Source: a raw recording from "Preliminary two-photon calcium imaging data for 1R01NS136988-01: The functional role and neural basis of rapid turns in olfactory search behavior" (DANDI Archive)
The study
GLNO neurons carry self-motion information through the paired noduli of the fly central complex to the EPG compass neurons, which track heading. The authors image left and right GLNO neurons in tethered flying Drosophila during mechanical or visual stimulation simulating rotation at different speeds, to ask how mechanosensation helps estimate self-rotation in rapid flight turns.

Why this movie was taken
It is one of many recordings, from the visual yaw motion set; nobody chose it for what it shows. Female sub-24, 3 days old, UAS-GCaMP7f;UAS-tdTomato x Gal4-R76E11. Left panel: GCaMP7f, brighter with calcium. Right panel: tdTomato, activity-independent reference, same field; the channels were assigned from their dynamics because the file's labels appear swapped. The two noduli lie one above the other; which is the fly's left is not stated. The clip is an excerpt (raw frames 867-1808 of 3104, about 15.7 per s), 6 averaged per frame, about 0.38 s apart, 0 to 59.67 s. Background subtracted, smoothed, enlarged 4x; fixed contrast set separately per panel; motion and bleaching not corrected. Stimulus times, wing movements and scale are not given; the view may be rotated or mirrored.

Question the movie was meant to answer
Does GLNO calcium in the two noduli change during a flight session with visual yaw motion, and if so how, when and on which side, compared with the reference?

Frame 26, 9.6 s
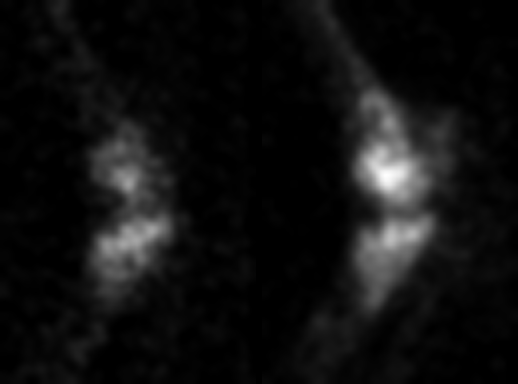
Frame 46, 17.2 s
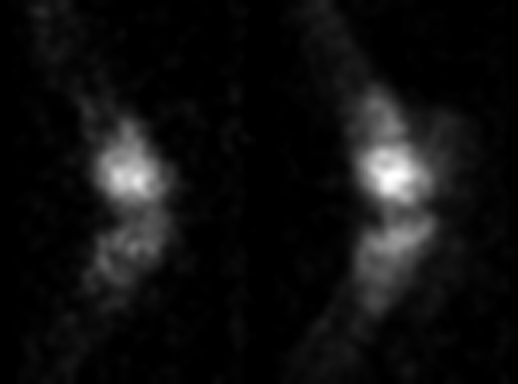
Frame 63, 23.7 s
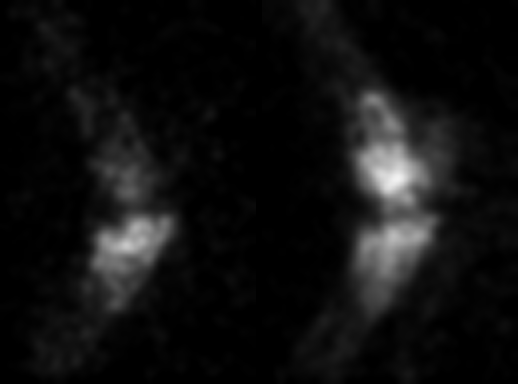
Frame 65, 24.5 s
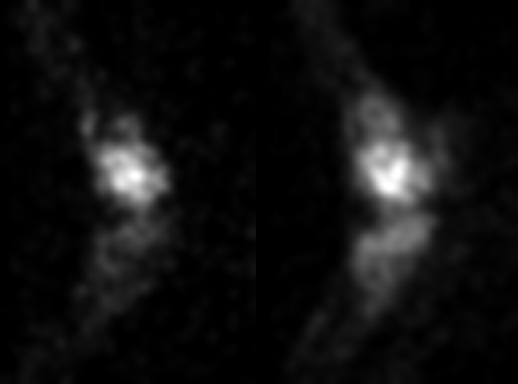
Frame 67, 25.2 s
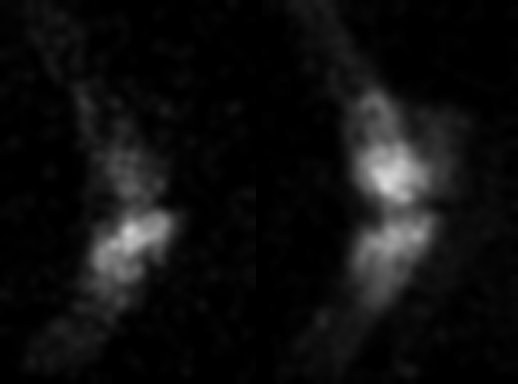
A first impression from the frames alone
Shared activation of both GLNO arbors in a pair that otherwise alternates. Frames: at 15.3 and 16.8 s both arbors hold substantial GCaMP7f together, with the upper falling to faint at 16.4 s in between. The matched states at 5.0, 8.4, 45.9 and 55.8 s are all dimmer, so the level at balance is not fixed. Established: a left-right difference in the noduli suits turn direction, while a sum could carry another variable such as speed, arousal or flight drive. Inference: besides the difference signal, the pair may carry a common signal that was raised for about two seconds here. The alternative is rapid left-right alternation blurred by averaging six raw frames and by slow GCaMP7f decay; the dip at 16.4 s makes this a real possibility.

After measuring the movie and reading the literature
Paired turn-signal neurons sometimes overlap or both pause
In a tethered fruit fly, the left and right members of a turn-signalling neuron pair mostly take turns being active, and two moments when both looked bright (at 15 and 17 seconds) are real but separate one-frame overlaps, not the sustained joint activation first suggested.

The decisive test, the sum of both arbors at full rate aligned to stimulus and wingbeat, cannot be run here, so cause is untested.

GLNO neurons bring self-motion information to the noduli and so to the fly's compass. In this session the two arbors mostly take turns: their calcium correlates at -0.76 and the difference carries 8.5 times the variance of the sum. The first reader saw both bright at 15.3 and 16.8 s and suggested a shared signal raised for about two seconds.

Both overlaps are real: in 2 of 8 frames both arbors stand at 0.55-0.69 of their range. Noise is small, far-from-midline parts agree, tdTomato-only tissue dims as the arbors brighten in the second event, and motion does not track the sum. Red inside the arbors follows green, probably bleed-through.

The two-second rise is not there. The sum drops to 0.49 between the overlaps, 143rd-151st of 157 under every normalisation, and frame 86 is a brighter balanced state in 12 of 12. Against me, the overlaps rank 2nd-5th if bleaching is left uncorrected, and 10th-14th otherwise.

What survives is that balance has no fixed level: sums span 0.15-1.46 over 27 balanced frames. At 55.5-55.8 s both arbors are nearly silent, then recover together. Complementary drive with added joint pauses came near the observed figures but made too many joint-high and joint-low frames. Pause-free models can make joint highs, or with slow rise or strong nonlinearity joint lows, but none of those tried made both or the 3 observed simultaneous rises, which are only two events. Averaging six raw frames and slow calcium decay could have produced the two overlaps by blurring a reversal; the excerpt and projection do not explain them. I infer push-pull with occasional joint pauses, at about 65%.

The balance level varies in 5 of 5 other movies. Joint-high frames repeat in 4 of 5, or 3 of 5 when the image is still; 156 has none. The sum is relatively larger in 2 of 2 mechanosensory movies, still frames only, including joint activation near 50 s in 132. Two flies cannot separate stimulus from individual or pauses in flight.

No source paper exists. The nearest opened, PMC5440168, reports P-EN flip-flopping in the noduli of walking flies with roughly constant total activity. New here is only the GLNO case in tethered flight sessions, with a sum that is not constant in six movies.

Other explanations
1. Complementary alternation with no shared component, plus decay, averaging or nonlinearity: about 18% for the whole movie, higher for the two target frames alone. For: slow decay alone makes joint-high frames. Joint lows are also possible without pauses: slow rise with Hill 2.3 gave 6.6 joint-low frames per 157, graded drive with Hill 4 gave 33; this corrects my earlier view. Against: none of the 18 distinct pause-free settings (7 in a check, 6 in a check and 6 in a check, one shared) gave both low and high balance, and co-rises were 0-0.5 per 157 frames, against 3 observed. Not every kinetic setting was tried.
2. A positive shared drive (speed, arousal, flight) raised at 15-17 s: about 14%. For: both arbors rise into frame 45; the two overlaps rank 2nd-5th without bleaching correction; elsewhere sums rise from 1.00 to 1.47 (162, 45.9 s) and 0.87 to 2.00 (132, 30.6 s), not from a trough. Against: the sum falls to 0.49 midway.
3. Motion, focus, gain or bleed artefact: under 3%. Against: tissue control, shifts and far halves. Red in the arbors does rise with green.
4. Noise: under 1%.

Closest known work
Nearest opened: PMC5440168 (passages). P-EN neurons show flip-flopping calcium in the paired noduli of walking flies; the right-left difference correlates with angular velocity (R=0.65), forward speed matters little, and total P-EN activity is described as roughly constant. Same: antagonism in the noduli. Differs: P-EN not GLNO, walking not flight, constancy inferred from single-cell tuning. Left as new: only that GLNO in tethered flight sessions also alternate and that their sum is not constant in the 6 movies measured.
PMC9477501 (GLNO passages opened): GLNO give input to PEN; those passages are anatomy, not imaging.
PMC10175609 (passages opened): locust P-EN-like CL2 neurons respond oppositely to left and right yaw; proposes that TN/GLNO might do so; other central-complex neurons respond to optic flow of any direction.
PMC10354172 (passages opened): says bee TN neurons respond weakly or not to yaw; other cells and species.
PMC11703117, PMC6283239: search abstracts only, not opened.

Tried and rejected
- Motion, focus or gain as the cause of the overlaps: rejected.
- Spill between adjacent ROIs: rejected by far-from-midline halves.
- Normalisation as the cause of the variable balance: rejected in 12 of 12 variants, but the rank of the overlaps does depend on bleaching correction.
- My own claim that pause-free complementary drive cannot make joint lows: withdrawn after slow-rise and strongly supralinear models made them. No pause-free model tried made low and high balance together.
- Counting 134 as a joint-high repeat: withdrawn, no such frame when the image is still.
- Literature: open papers only; a last search for GLNO alone was refused because searches had run out.

